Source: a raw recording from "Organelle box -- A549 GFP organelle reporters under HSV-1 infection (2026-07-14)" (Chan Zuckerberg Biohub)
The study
Live human lung adenocarcinoma cells (A549), each well carrying one GFP-tagged organelle marker, are left uninfected or infected with mCherry-tagged herpes simplex virus 1 at MOI 3 and imaged on a spinning-disk confocal.

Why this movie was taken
It is one of 18 uninfected control fields (wells A5, B5) for the PNPLA2 marker, to set beside 32 infected fields (wells C5, D5). It was not chosen for what it shows and may be uneventful. Top left: GFP-tagged PNPLA2, a marker for lipid droplets, as a maximum projection that may not span the cells' whole depth. Top right: label-free phase, one plane. Bottom left: the virus's mCherry channel, one plane; no virus was added here. Bottom right: Hoechst (DNA), one plane. Seven frames, at 0, 3, 6, 9, 12, 15 and 18 h after virus was added to the infected wells; 0.351 µm per pixel. Cells can move, divide or detach unseen between frames. Fluorescence is shown at gamma 0.7 with fixed contrast; the brightest parts can saturate. Bleaching, drift and focus are not corrected. Fields of one well may overlap and are not independent replicates.

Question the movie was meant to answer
Without virus, what do the PNPLA2 signal, the cells and their nuclei look like over 18 h, and what, if anything, changes?

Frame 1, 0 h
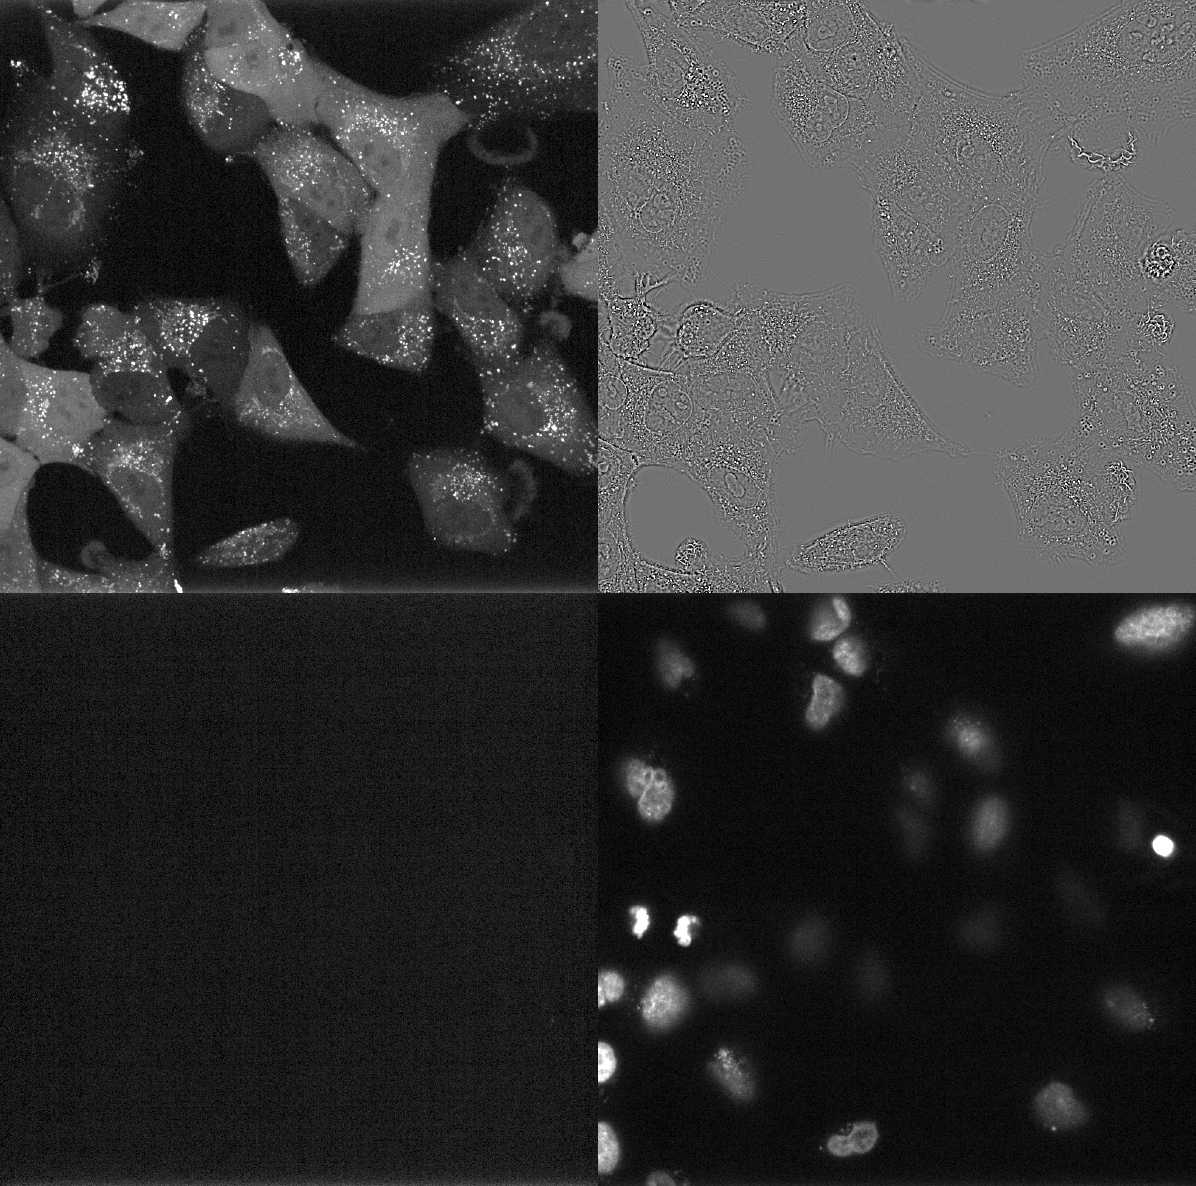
These A549 lung adenocarcinoma cells store spare fatty acids as triglyceride in lipid droplets. PNPLA2 (ATGL) is the lipase that starts breaking that triglyceride down, freeing fatty acids for mitochondria, membranes and signalling. It exchanges between cytosol and droplet surface, so the GFP tag marks both pools: bright puncta, often gathered beside the nucleus, over a diffuse haze. The haze differs greatly between neighbours, probably because they express different amounts of the tagged protein. Puncta show where the lipase sits, not how active it is. This well supplies the uninfected baseline for asking whether HSV-1 alters droplets, and the mCherry channel is accordingly empty.

The cells are mostly spread and attached in a loose, subconfluent layer with open space to migrate and grow into. The population is cycling: at the left, two compact, intensely Hoechst-stained chromatin masses lie side by side in rounded cells, fitting sister chromatid sets in late anaphase or telophase, with PNPLA2 puncta in both prospective daughters. One small, uniformly bright nucleus in a shrunken, granular cell at the right is probably pyknotic, so some death precedes any treatment effect. Several interphase nuclei are lobed or indented. Faint nuclei may simply lie outside the single Hoechst plane.

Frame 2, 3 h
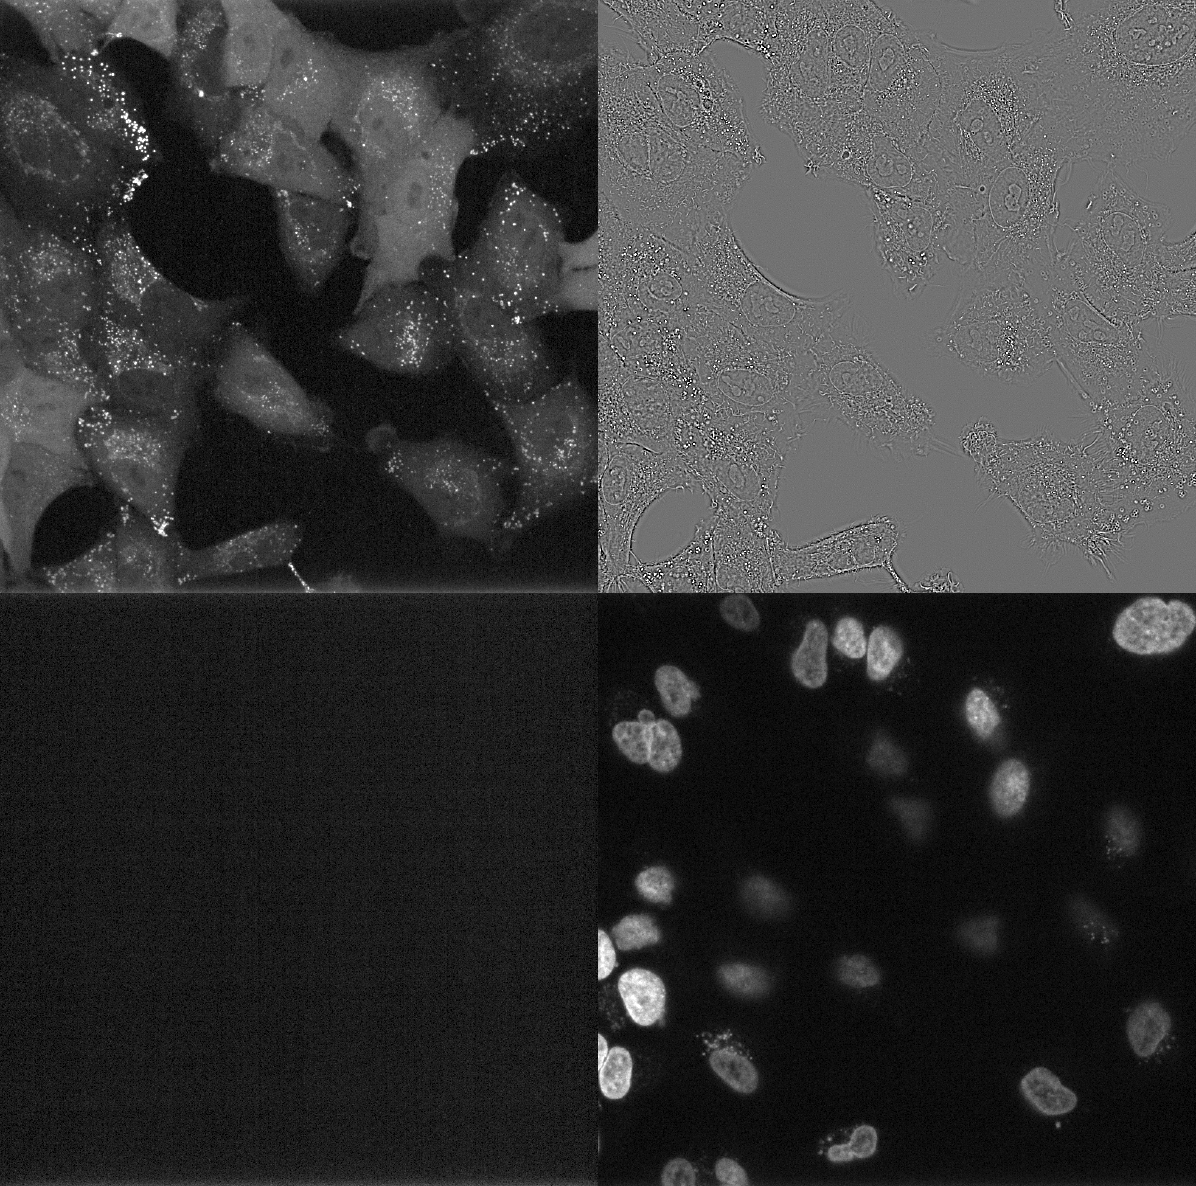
The dividing cell has probably completed mitosis: where the two condensed chromatin masses lay, two paler, slightly irregular nuclei now sit close together in flattened cytoplasm. This fits daughters that decondensed their chromatin, rebuilt nuclear envelopes and re-spread in early G1, although the 3 h gap hides the steps. Neighbours have spread and shifted, closing much of the space between the left-hand cell groups. The pyknotic nucleus is gone from the plane, probably because the dead cell detached.

PNPLA2 has become less punctate across the population: the signal held in puncta is about 30% lower, while total PNPLA2 signal in the field is almost unchanged. Simple bleaching of the whole pool therefore does not explain it; droplets shrinking through lipolysis, lipase leaving them, or a focus change with cell thinning could. Puncta have also moved. In the upper left, a cell whose brightest puncta clustered beside its nucleus at 0 h now has a row along its free margin, while other cells keep perinuclear clusters. Droplets can travel along microtubules, so outward transport is plausible; new lipase recruitment to peripheral droplets could look the same. Nuclei look sharper, so their brightness is not evidence of more DNA.

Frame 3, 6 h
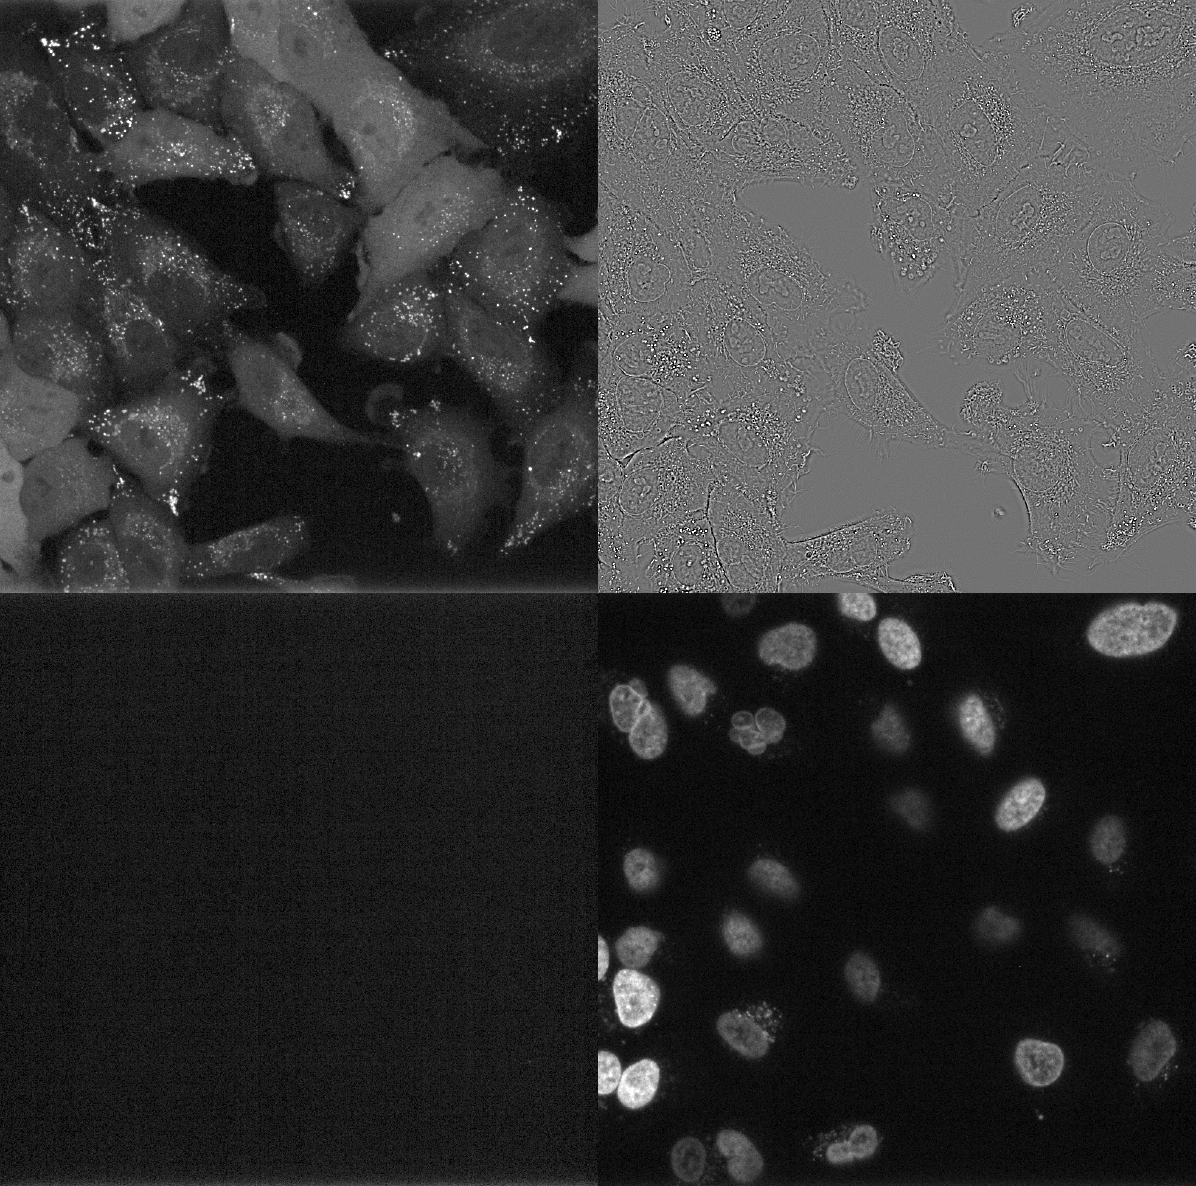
The cells keep migrating and reshaping, and the open space shrinks. In the upper left, a wedge-shaped cell now occupies part of the gap, with PNPLA2 puncta bunched at its forward tip. The bright row along its neighbour's margin has broken into clumps, so that peripheral arrangement was transient; movement of droplets, of the lipase or of the cell edge could each explain it.

The wedge cell's nucleus is a cluster of rounded lobes with pale interiors and distinct rims. Its chromatin is not condensed and the cell is well spread, which argues against apoptosis. The cell probably migrated in: at 3 h a cell with similar PNPLA2 haze reached in from the upper edge, its nucleus out of view, and that spot is now vacated. The lobed nucleus was then probably formed earlier, by missegregation or a failed mitosis, rather than in this interval.

In the lower centre, a cell has stretched toward its neighbour through a thin process. Small Hoechst-positive puncta beside several nuclei persist, perhaps dye in acidic vesicles or mitochondrial DNA. In this uninfected well, neither they nor lobed nuclei can be attributed to HSV-1.

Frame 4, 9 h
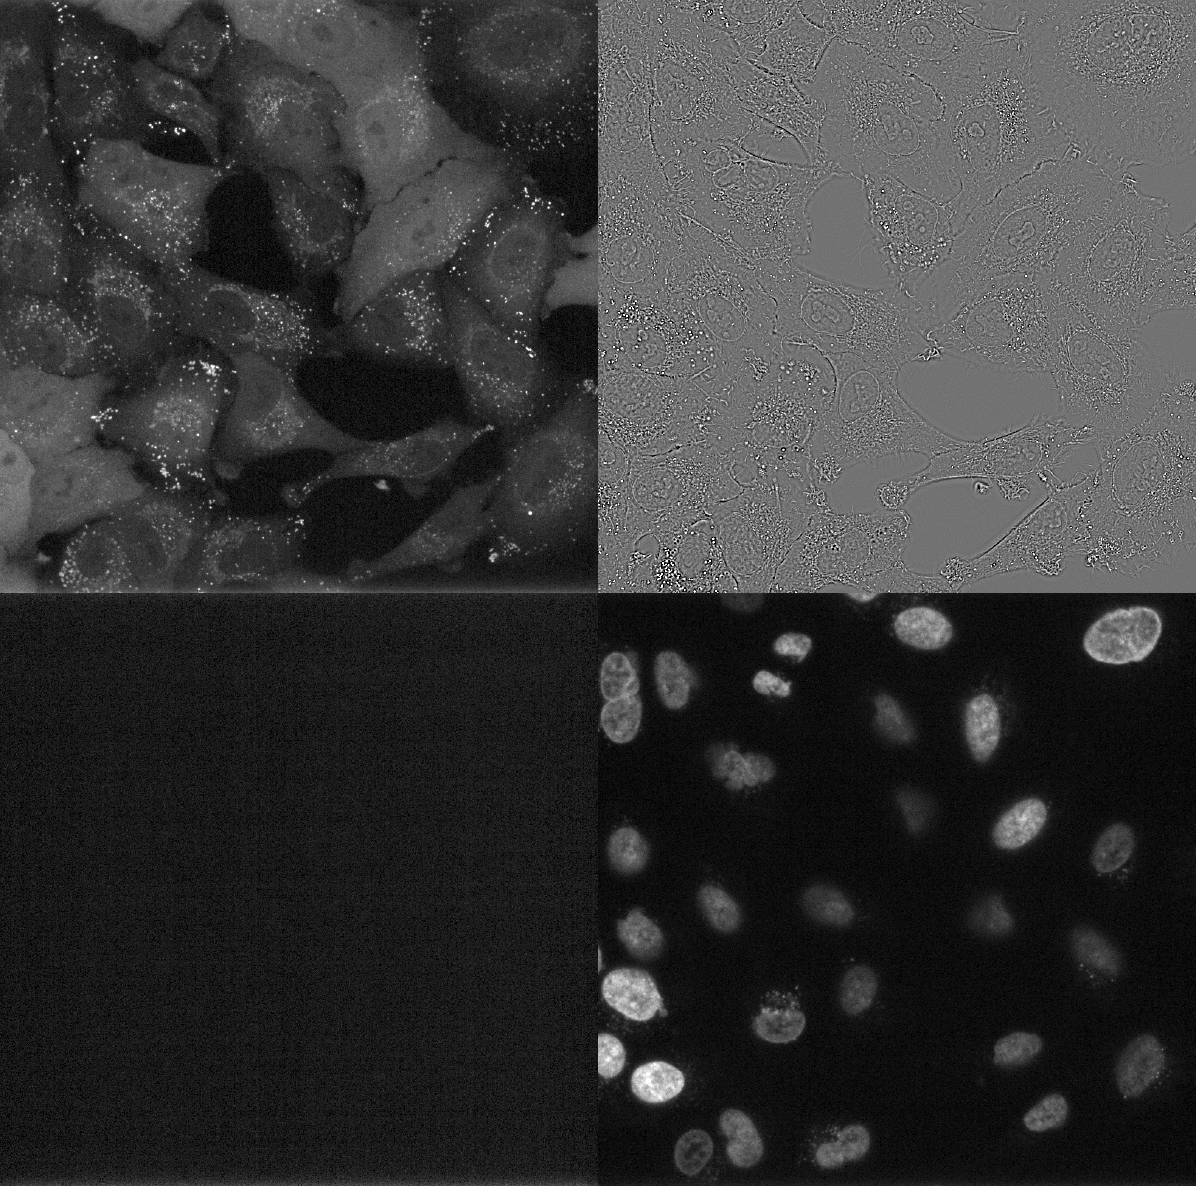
The uninfected population is still proliferating: two cells have probably divided since 6 h. In the upper left, one large nucleus has been replaced by two small, bright, irregular nuclei in neighbouring small cells, fitting daughters just out of telophase whose chromatin is still compact. At the lower right, one nucleus has given way to two smaller, smoother ones in separate elongated cells, suggesting an earlier division followed by re-spreading and migration apart. Both pairs carry PNPLA2 puncta, so lipase-marked droplets were probably shared out at division, though how evenly I cannot judge.

Cells on the two sides of the central gap now meet, breaking it into smaller pockets through spreading and migration. The wedge cell has broadened and kept its multilobed nucleus, further evidence that it is viable. At the lower left, a nucleus is flattened beneath its cap of Hoechst puncta, probably indented by crowded juxtanuclear organelles. Across the population, the PNPLA2 signal in puncta is about a fifth lower than at 6 h while total PNPLA2 signal is nearly steady, so the lipase looks less concentrated on droplets; smaller droplets, released lipase and thinner, differently focused cells remain possible causes.

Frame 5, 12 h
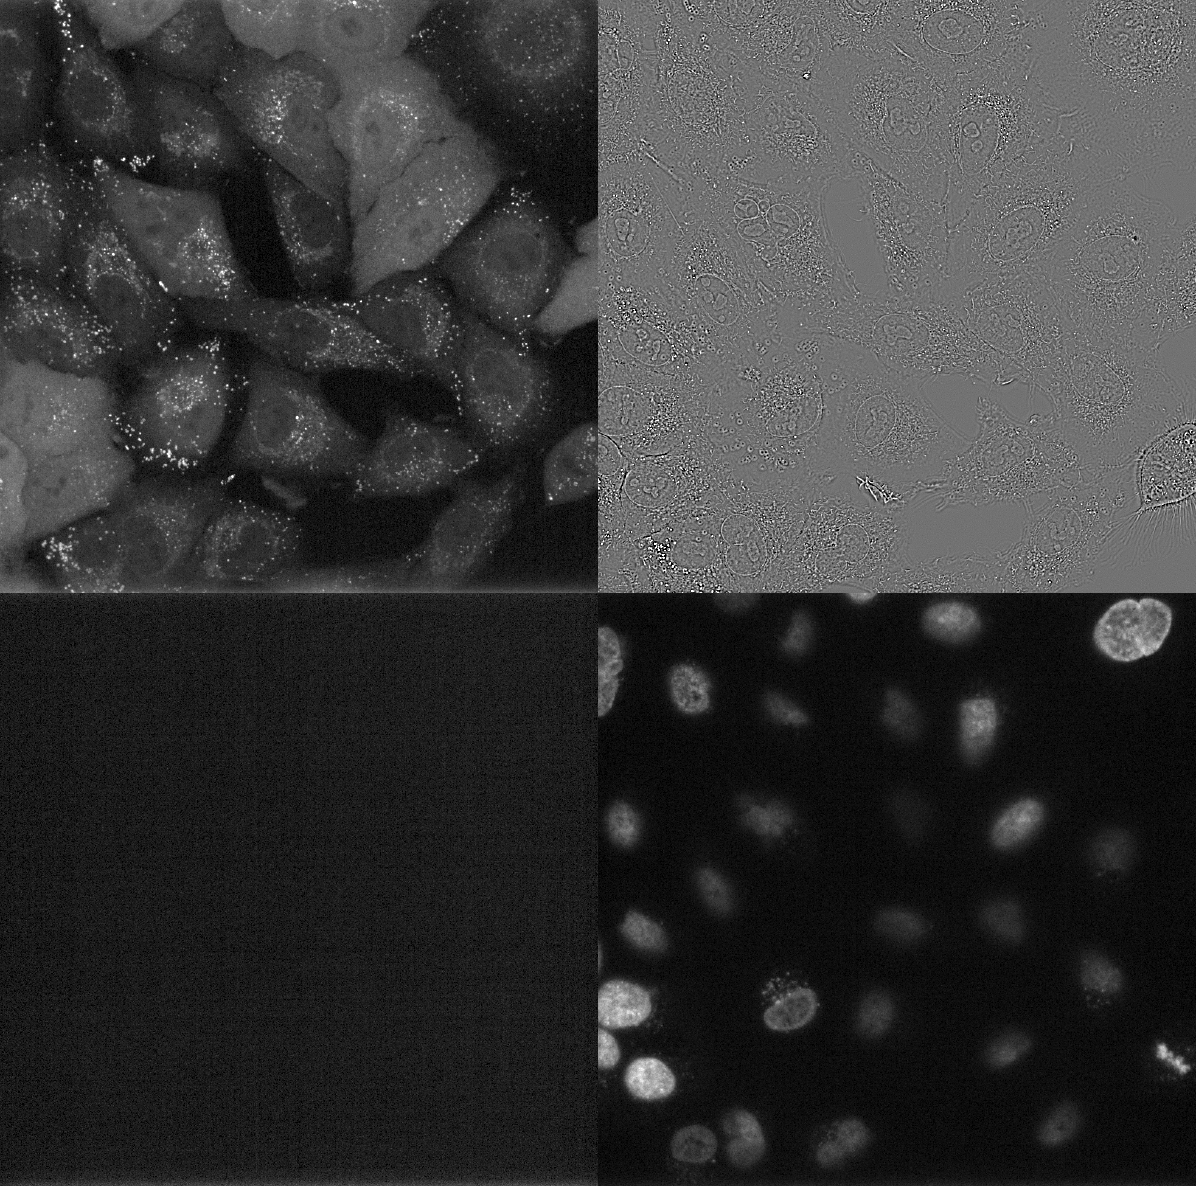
The uninfected population is still cycling. At the lower right a cell has entered mitosis: its chromatin is condensed into a bright, slightly ragged bar, fitting late prometaphase or a metaphase plate seen edge-on. The cell has rounded up, leaving fine retraction fibres that mark its former spread area and probably still anchor it. It is probably the flat cell whose interphase nucleus lay nearby at 9 h. PNPLA2 puncta remain in it, so the lipase-marked structures persist through mitotic entry.

The upper-left pair now have paler, less compact nuclei in spread cytoplasm, which supports recent daughters decondensing their chromatin in G1. Many nuclei elsewhere also blurred and dimmed, probably from focus, so brightness alone proves little. The lower-left nucleus has turned but stays oval and flattened on the side facing its Hoechst puncta, so that deformation has lasted at least 3 h. In the same cell, PNPLA2 puncta now line an arc of the margin as well as clustering beside the nucleus.

The lower-centre cell has drawn in its long process and broadened, while neighbours narrow the gaps. PNPLA2 puncta keep rearranging cell by cell, with no clear population-wide change since 9 h.

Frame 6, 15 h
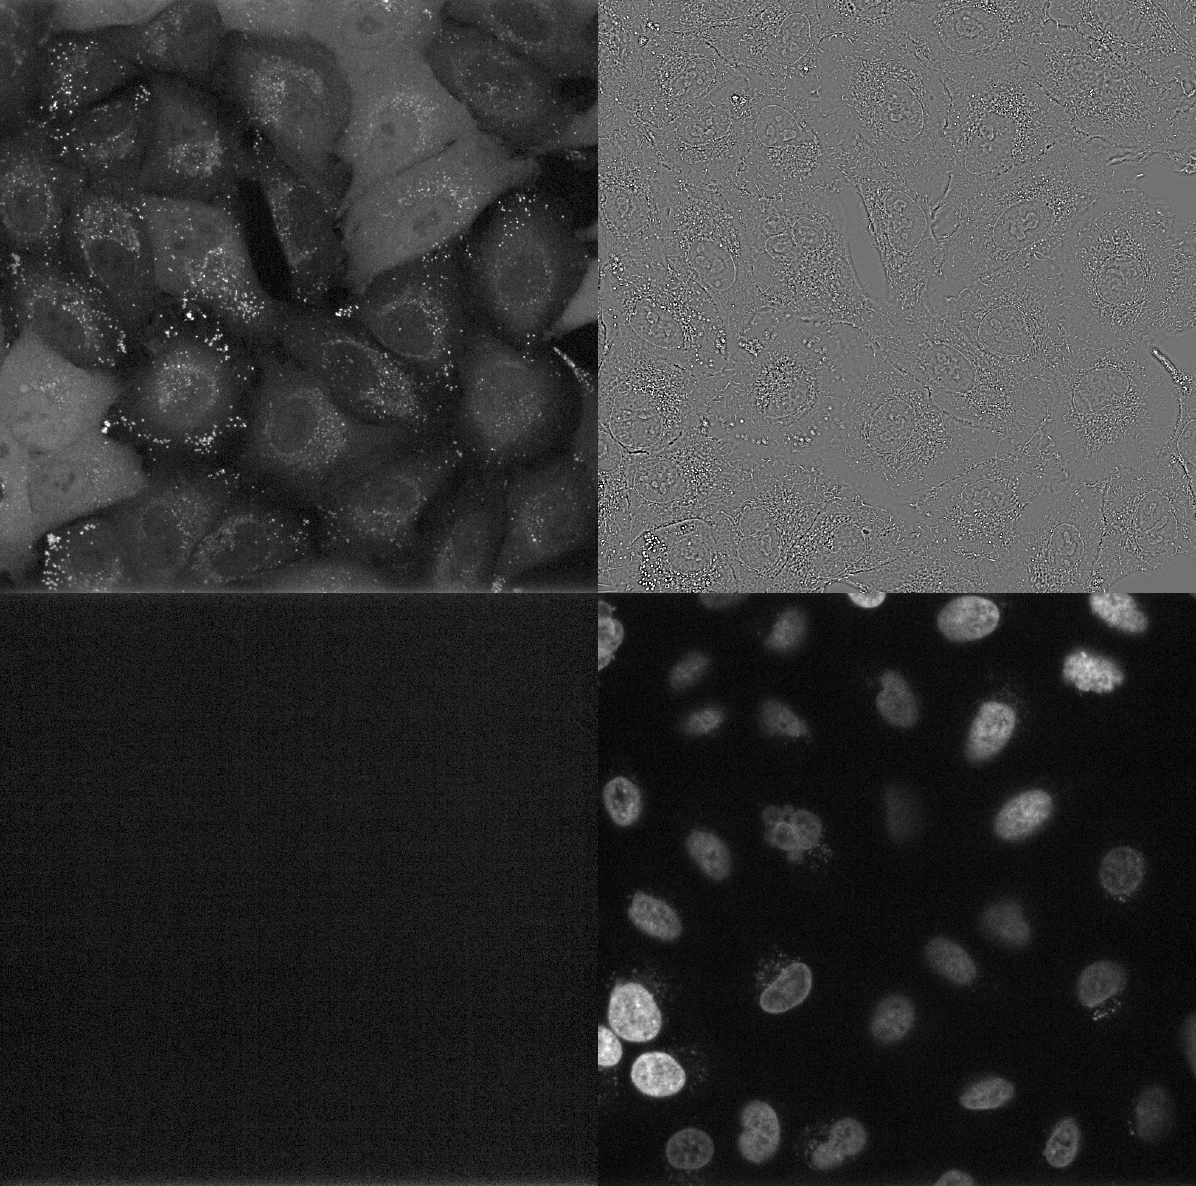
The uninfected population has gone through a burst of division. In the upper right, the cell with a very large, notched nucleus has been replaced by two adjacent cells with the same dim PNPLA2 haze. Their bright, lumpy nuclei fit daughters whose chromatin is still decondensing. In the upper left, one coarsely textured nucleus, perhaps already preparing for mitosis at 12 h, has given way to two small ones, and PNPLA2 puncta lie in both cells. The rounded mitotic cell at the lower right has probably divided and re-spread: a flat cell with an interphase nucleus now lies there, and a second nucleus at the field edge may be its sister.

New and spreading cells have filled most gaps, leaving a narrow slit beside the wedge cell. In the lower-left cell, the marginal arc of PNPLA2 puncta has extended into a nearly complete ring, where phase shows rounded granules, supporting enlarged or clustered droplets. Its nucleus is still flattened beside its Hoechst puncta and has become somewhat more elongated. Over the whole population, the PNPLA2 signal in puncta has slipped by about a sixth since 12 h, so the ring is one cell's rearrangement, not a general gain of lipase on droplets.

